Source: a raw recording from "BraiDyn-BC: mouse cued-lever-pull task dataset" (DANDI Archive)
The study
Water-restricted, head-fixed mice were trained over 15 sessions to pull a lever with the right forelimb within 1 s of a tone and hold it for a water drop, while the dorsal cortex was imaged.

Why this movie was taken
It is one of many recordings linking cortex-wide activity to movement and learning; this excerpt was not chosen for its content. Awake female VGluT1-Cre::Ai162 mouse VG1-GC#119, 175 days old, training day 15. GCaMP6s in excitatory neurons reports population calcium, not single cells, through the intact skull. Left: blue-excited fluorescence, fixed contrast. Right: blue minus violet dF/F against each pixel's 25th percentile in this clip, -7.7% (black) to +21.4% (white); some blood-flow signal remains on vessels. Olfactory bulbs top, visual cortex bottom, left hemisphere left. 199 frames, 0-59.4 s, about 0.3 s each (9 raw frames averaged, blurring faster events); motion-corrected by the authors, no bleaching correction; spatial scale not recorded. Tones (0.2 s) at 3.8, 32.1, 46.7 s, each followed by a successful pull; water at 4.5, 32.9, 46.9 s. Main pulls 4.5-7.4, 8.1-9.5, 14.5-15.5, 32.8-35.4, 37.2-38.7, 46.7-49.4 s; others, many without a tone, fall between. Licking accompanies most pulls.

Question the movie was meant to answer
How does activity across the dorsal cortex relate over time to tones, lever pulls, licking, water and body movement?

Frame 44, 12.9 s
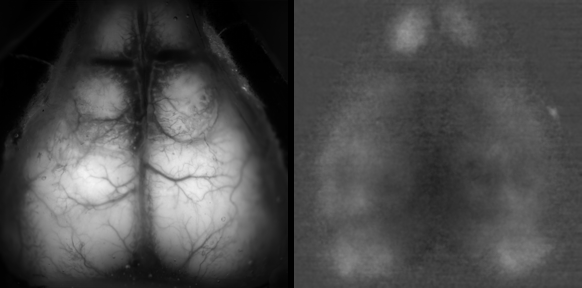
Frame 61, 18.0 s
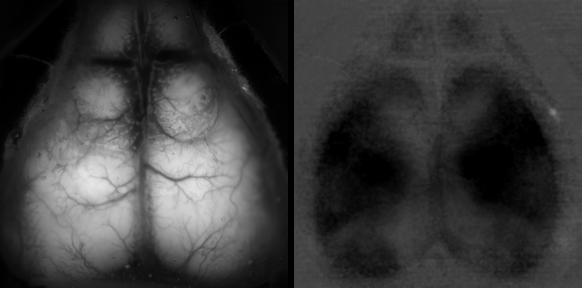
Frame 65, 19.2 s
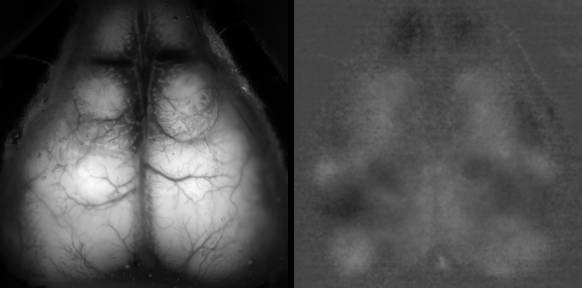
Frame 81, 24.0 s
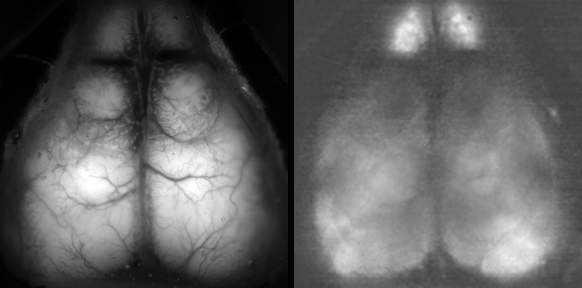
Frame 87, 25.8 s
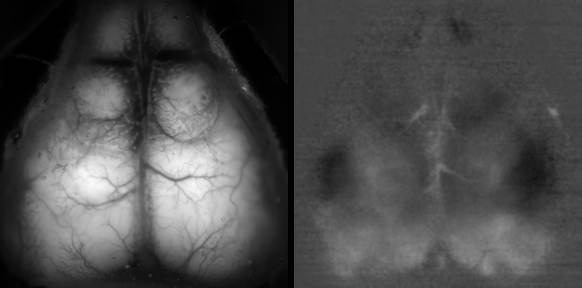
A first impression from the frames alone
A medial network rises while limb cortex is still deeply suppressed, just before some pulls. Seen: at 18.6 s the whole midline territory is raised while limb cortex on both sides is at the display floor. Related patterns appear at 32.4-32.7 s and 42.0-42.3 s, and weakly at 56.4-56.7 s. The active states at 8.4, 28.8 and 33.9 s look nearly like its inverse, with limb and anterolateral motor cortex high and a low medial frontal patch. Known from the log: pulls follow at 18.7, 32.8, 42.8 and 57.1 s, and only the one at 32.8 s had a tone. Inference: two partly opposed networks may hand over in a fixed order, medial to lateral, when the animal starts a movement. The midline sinus was dark at 18.3 and 42.0 s, so the earliest rise is hard to blame on that vein. Alternatives are unrecorded movement before the lever moves, or a general state change.

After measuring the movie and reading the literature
Limb cortex sinks in pauses; midline cortex less
In 61 of 63 pauses between lever pulls, across six movies of four mice, activity in limb cortex fell relative to activity along the brain's midline, so the midline can look switched on just before a pull, but this follows from the pause and was not shown to announce the pull or to start it.

The tests that would decide this cannot be run here: there is no paw or face video and no 30 Hz data, so whether midline cortex rises before limb cortex, or before the first small movement, is untested. Two tests that could be run came out against the first reader's interpretation.

What is seen is narrower. In one frame wholly before the uncued 18.7 s pull, medial frontal cortex steps from -2.0% to +2.3% while limb cortex stays at -7.0%; blue fluorescence shows it alone, with the midline sinus below baseline. Of the four named events this is the only clean one; the 18.6, 32.7 and 42.6 s frames already contain the pull. The literal pattern, medial above and limb below baseline, precedes 28 of 74 isolated pulls in six movies of four mice.

During pauses limb cortex falls in 57 of 63 and the medial-minus-limb difference grows in 61 of 63, but medial cortex itself rises in only 35 of 63. The striking midline band is therefore mostly limb cortex falling away from a steadier midline. Against pause frames of equal age with no pull near, 57 pre-pull frames differ by 0.01 (95% -1.0 to 0.94), and an added 1% would have been detected. Movies disagree (four positive, two negative; VG1-GC#51 6 of 6), so a link in some mice remains open. Medial level alone is higher before pulls (+1.42, p 0.0024), with limb similar (+1.41, p 0.18). With a detector corrected to catch the 18.3 s event, medial bursts occur in 10 of 144 frames near pulls and 17 of 315 farther away (p 0.53).

Medial cortex reaches half its rise earlier in blue in 57 of 72 pulls. That looks like a handover, but identical onsets with a brief medial and a long limb response, averaged in 0.3 s frames, give lags as large (-0.18 to -0.28 s). The averaging could have produced the order. The 25th-percentile baseline and clip choice set what counts as raised, and violet subtraction deepens limb troughs, though the opposition persists in blue alone.

The source plots pull-aligned maps (Fig. 7b,c, not seen) without describing this in the text read. The nearest paper opened, PMC9671502, reports motor and limb decreases before self-initiated pulls. What is left as new is a regional difference in that decrease.

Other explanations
Medial-to-lateral handover at movement start, about 10%. FOR: frame 62; medial reaches half its rise earlier in blue in 57 of 72 pulls (later in 5), steepest rise earlier in 24, same in 49, later in 1 of 74. AGAINST: a simulation with IDENTICAL onsets, a brief medial and a long limb response, and 0.3 s averaging gives half-rise lags of -0.18 to -0.28 s, and steepest rise earlier in 13 to 24 of 36 runs and never later, so the measured lag is not evidence of order. In blue it is near zero in VG1-GC#53 and VG1-GC#63. Medial change from -0.9 to -0.3 s before pulls is +0.52, p 0.22.
Medial bursts specific to pulls, about 10%. My first detector missed frame 62 (limb change 0.33, limit 0.3). Corrected to 0.6 it finds it: 10 of 144 frames within 0.6 s of a pull, 17 of 315 farther away, p 0.53; at limit 1.0, 13 of 144 and 19 of 315, p 0.24. The direction favours pulls, not significantly.
Blood flow: sole cause about 5%. Blue alone keeps the step and the sinus is dark in frame 62, but inferred violet in limb cortex rises in pauses, so subtraction deepens limb troughs, and sinus branches flash at onset.
Tone: possible at 32.4 s only; 18.7, 42.8 and 57.1 s were uncued.

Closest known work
Nearest opened: PMC9671502 (passages), self-initiated lever pulls with wide-field calcium imaging. Same: motor, limb and retrosplenial signals decrease seconds before rewarded pulls, at preferred slow-oscillation phases, with less body movement before pulls. Differs: no midline-limb contrast or medial lead in the passages read. What is left as new is only that limb cortex falls further than midline cortex in pauses of this task.
PMC13738511 / PMC13746218 (opened, abstract only): phase of a resting rotational mode predicts whether a cue evokes a lever pull. No midline-limb map in the abstract.
PMC12871110 (passages): a parietal-retrosplenial motif correlates with movement 1 s before spontaneous forepaw movement, a motor motif 0.6 s before, in control mice. No task or limb suppression.
PMC10120783 (passages): M2 connectivity rises at spontaneous locomotion start. Connectivity, not level.
PMC13313688 (passages): retrosplenial cortex first to show context after whisker stimuli.
Alternating midline and somatomotor modules at rest are a recalled lead; a title search did not return that paper.

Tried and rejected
Shift test as evidence for a pull link: rejected, isolated pulls follow pauses by selection. Half-rise lag as evidence of order: rejected after the same-onset simulation. First burst detector: rejected because it missed the reference event, rerun in a check. Sole vessel origin: rejected by blue-only traces. Cue origin: rejected for the uncued pulls; medial change -0.9 to -0.3 s was +0.62 cued and +0.49 uncued, neither significant.
Results against the pause reading: medial level higher before pulls (+1.42, p 0.0024); matched difference positive in 4 of 6 movies, VG1-GC#51 6 of 6; burst odds ratios 1.2 to 1.7 toward pulls, none significant.
Results against a pull signal: medial-minus-limb peaks 1.6-3 s before the next pull in other movies.
Could not be run: raw 30 Hz frames, measured violet images (violet inferred as blue dF/F minus right panel), atlas registration (ROIs placed by eye), paw and face video.

